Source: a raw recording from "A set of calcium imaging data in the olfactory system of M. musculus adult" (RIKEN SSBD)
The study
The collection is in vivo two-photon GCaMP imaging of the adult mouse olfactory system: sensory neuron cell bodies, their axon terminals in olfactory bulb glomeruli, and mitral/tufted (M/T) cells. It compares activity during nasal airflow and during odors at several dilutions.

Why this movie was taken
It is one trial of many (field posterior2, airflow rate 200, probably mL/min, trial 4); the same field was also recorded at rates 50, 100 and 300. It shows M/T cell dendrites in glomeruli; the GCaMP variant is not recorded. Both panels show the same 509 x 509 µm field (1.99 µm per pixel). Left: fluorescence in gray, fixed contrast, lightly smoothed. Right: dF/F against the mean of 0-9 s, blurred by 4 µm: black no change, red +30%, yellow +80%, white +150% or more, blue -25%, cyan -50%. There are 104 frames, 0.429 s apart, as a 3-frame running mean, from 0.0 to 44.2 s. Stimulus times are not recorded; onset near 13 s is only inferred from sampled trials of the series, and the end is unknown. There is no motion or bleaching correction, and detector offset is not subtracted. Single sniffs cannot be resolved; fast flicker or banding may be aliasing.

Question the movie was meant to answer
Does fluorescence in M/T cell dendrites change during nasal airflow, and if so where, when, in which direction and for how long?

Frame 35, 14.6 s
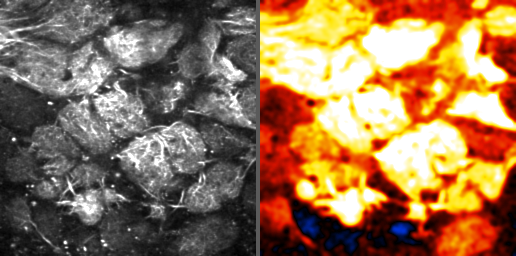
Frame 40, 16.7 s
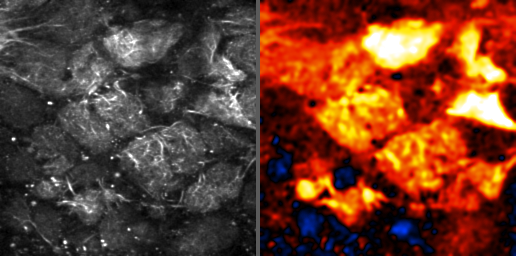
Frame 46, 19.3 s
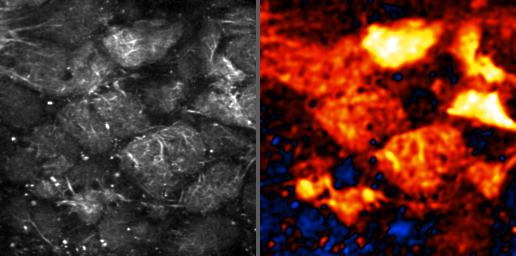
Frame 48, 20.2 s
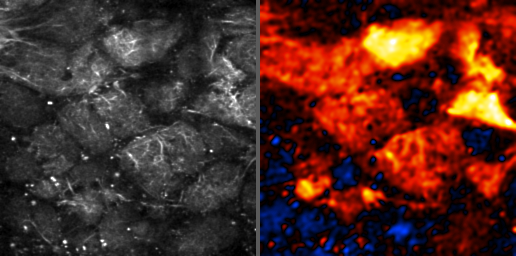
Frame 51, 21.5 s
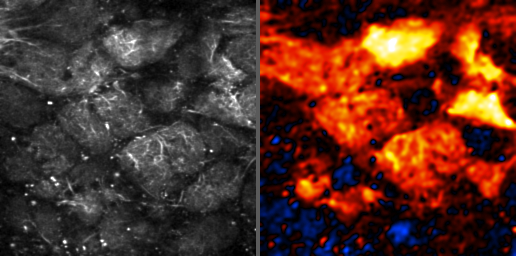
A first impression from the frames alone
A glomerulus held down during airflow switches to strong excitation as the other channels fade. Its tufts sit about 7-10% below their mean while neighbours are excited. They rise to about 17% at 24.0 s, about 40% at 24.5 s and about 75% at 25.3 s, then fade over several seconds. The off-phase is as large as many on-responses and fills one sharply bounded neuropil. The earlier notes record that at rate 50 the switch came by about 19 s, as neighbours faded there. If airflow lasted equally long at both rates, the switch follows loss of neighbouring activity rather than the end of airflow, which would favour release from lateral inhibition over an off-response in the sensory axons. That step is inference.

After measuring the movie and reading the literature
One glomerulus lights up when airflow apparently stops
In 6 of 6 recordings of one field in the mouse smell centre, one small unit dips below its resting level after nasal airflow starts and lights up strongly about ten seconds later, probably when the air stops, and with gentle flow it begins to brighten early.

First, what is missing: there is no stimulus trace, no axon imaging of this field, no drug test, and flow duration does not vary. Airflow offset and inhibition are therefore inferred.

What is seen: a small oval glomerulus does not rise when its neighbours rise by about 250%. In the main movie it sinks to -16% by 18 s, turns on at about 24 s, peaks at +125% at 25.3 s and fades over more than ten seconds. The early dip and the late step appear in 6 of 6 movies of this one field. Movement is at most one pixel, the core is unsaturated, and no mask position clear of it steps by more than 41%, against 84-125% here. The running mean can shift timing by about a frame; it cannot create the sequence.

The first reader held that the switch follows loss of neighbouring activity, because at rate 50 it seemed to come by 19 s. There are two events. During flow the tuft climbs early at 50 (+48%) and 100 (+17%), 2 of 2 movies, and stays below baseline at 200 and 300, 4 of 4. The main step comes 10.1 to 10.9 s after neighbour onset in 6 of 6. At rate 50 the neighbours were already silent: across the step 1 of 225 tiles falls by more than 10 points and 60, including the target's own, rise. One edge glomerulus does slip from 14 to 0% just before, so loss of visible activity is very unlikely, not impossible, as trigger. At 100-300 the excited glomeruli collapse at 24.0 s in 5 of 5. The simplest inference is an off-response to a fixed airflow of about 10 s, the outcome the reader named as refuting, for the main step.

The early climb remains compatible with lateral release. But flow rate sets both quantities, low rates have one movie each, and the tuft keeps climbing after neighbours are flat. Suppression of sensory axons would give the same order; PMC8059884 finds M/T suppression nearly always with reduced glutamate input. Rebound is not general: of the suppressed glomeruli measured, one rebounds weakly, one stays negative after offset at 200-300, and one recovers only at low rates. A second strong off-responder sits at the right edge.

Odour off-responses and rebound are known in M/T glomeruli (PMC13066794) and juxtaglomerular cells (PMC3578271). Left as new is one driven by airflow alone with this rate dependence, unless the unread source paper plots it. Imaging axons here and varying flow duration would decide.

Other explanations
Shares below are for the step; (b) and (c) may combine, so they do not sum to one.

(a) Lateral release alone for the whole event, about 5%. For: early climb follows neighbour fading in 2 of 2 low-rate movies. Against: step at 50 with 1 of 225 tiles falling. Cells out of plane or field cannot be excluded.

(b) Sensory axons suppressed by flow and rebounding, or excited by the pressure change at flow stop, about 40%. For: locked to inferred offset; PMC8059884 reports suppressed M/T calcium nearly always with suppressed glutamate input. Not tested: no axon movie of this field.

(c) Rebound after inhibition in M/T cells or local circuit, about 40%. For: dip precedes step in 6 of 6. Against a simple form: peak is largest at 50 (158%) and smallest at 300 (87%), though starting level contributes; step size 93-134 has no clear rate order. Glomerulus x141 y228, down about -22 to -38%, reaches only +12 to +49% later. Another (x203 y197), at -19 to -23% at rates 50 and 100, does not rebound in the seconds after the step (-7 and -9%), and at 200-300 becomes negative only after offset. So rebound is not general.

(d) Residual odour clearing or arriving as flow stops, about 15%. Not testable here.

(e) Motion, focus, bleaching, scatter, saturation: under 2%.

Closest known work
Nearest: PMC13066794 (opened passages): mouse M/T glomerular dendrites, GCaMP6f, 5 s odours; nearly exclusive ON and OFF ensembles, rebound after suppression, release of inhibition proposed. Same: preparation, sign sequence, seconds-long off phase. Differs: odour, awake, no airflow-rate series. Left as new: the same sequence with airflow only, and its early climb at low rates.

PMC3578271 (opened passages): juxtaglomerular cells with OFF responses whose latency follows odour duration. Same: offset locking. Differs: interneurons, odour; duration was varied there and not here.

PMC8059884 (opened passages): suppressed M/T calcium nearly always comes with suppressed glutamate input. Bears on mechanism.

PMC6597857 (opened passages): some M/T cells suppressed by inhaling clean air. Same: odourless-air suppression. Differs: no large off-response in the passages read.

PMC6397952 (opened passages): M/T cells that respond to odour decrements.

PMC13116878 (opened passages): cites earlier work, including Iwata 2017, for airflow responses in about half of glomeruli.

PMC3027679 (abstract only): nasal flow rate reshapes rat M/T odour responses.

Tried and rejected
- A first ROI (1,182 px) merged a left neighbour and showed a false +14 to +26% onset rise; in the tight core that rise vanishes.
- Drift, saturation, field-wide change tested. Field-wide change is not nil: at 50, 60 of 225 tiles, including the target's own, rise by more than 10 points at the step, most of them from below baseline, but by far less than the core.
- Search for other off-responders in all six movies gave three blobs, this one largest. It missed a glomerulus cut by the right edge (x246 y105) whose off-phase reaches 46-93%; it also rises at onset. So the target is not the only strong off-responder.
- Latency rechecked by maximum slope, which does not depend on starting level: 10.20, 10.36, 10.66, 10.54, 10.64, 10.88 s. Order holds.
- At 50 the excited-ROI 'fall' time of 26.05 s in a check is meaningless, since those ROIs were already near baseline.
- A small bright spot (x110 y200) near the core stays at about +50-60% at 50 until 19 s and falls to about 12% by 23 s. Local release from it during the early climb is possible; it rises again at the step.
- Suppressed neighbour x85 y175 recovers to +21% at 50 and +9% at 100 but stays at -10 to -18% at 200-300, so recovery at offset is not general.
- At 200-300 suppressed and off pixels within the core anticorrelate (about -0.55), expected if active pixels are suppressed most, but not tested.
- A check failed on an import; search limit reached at a check.

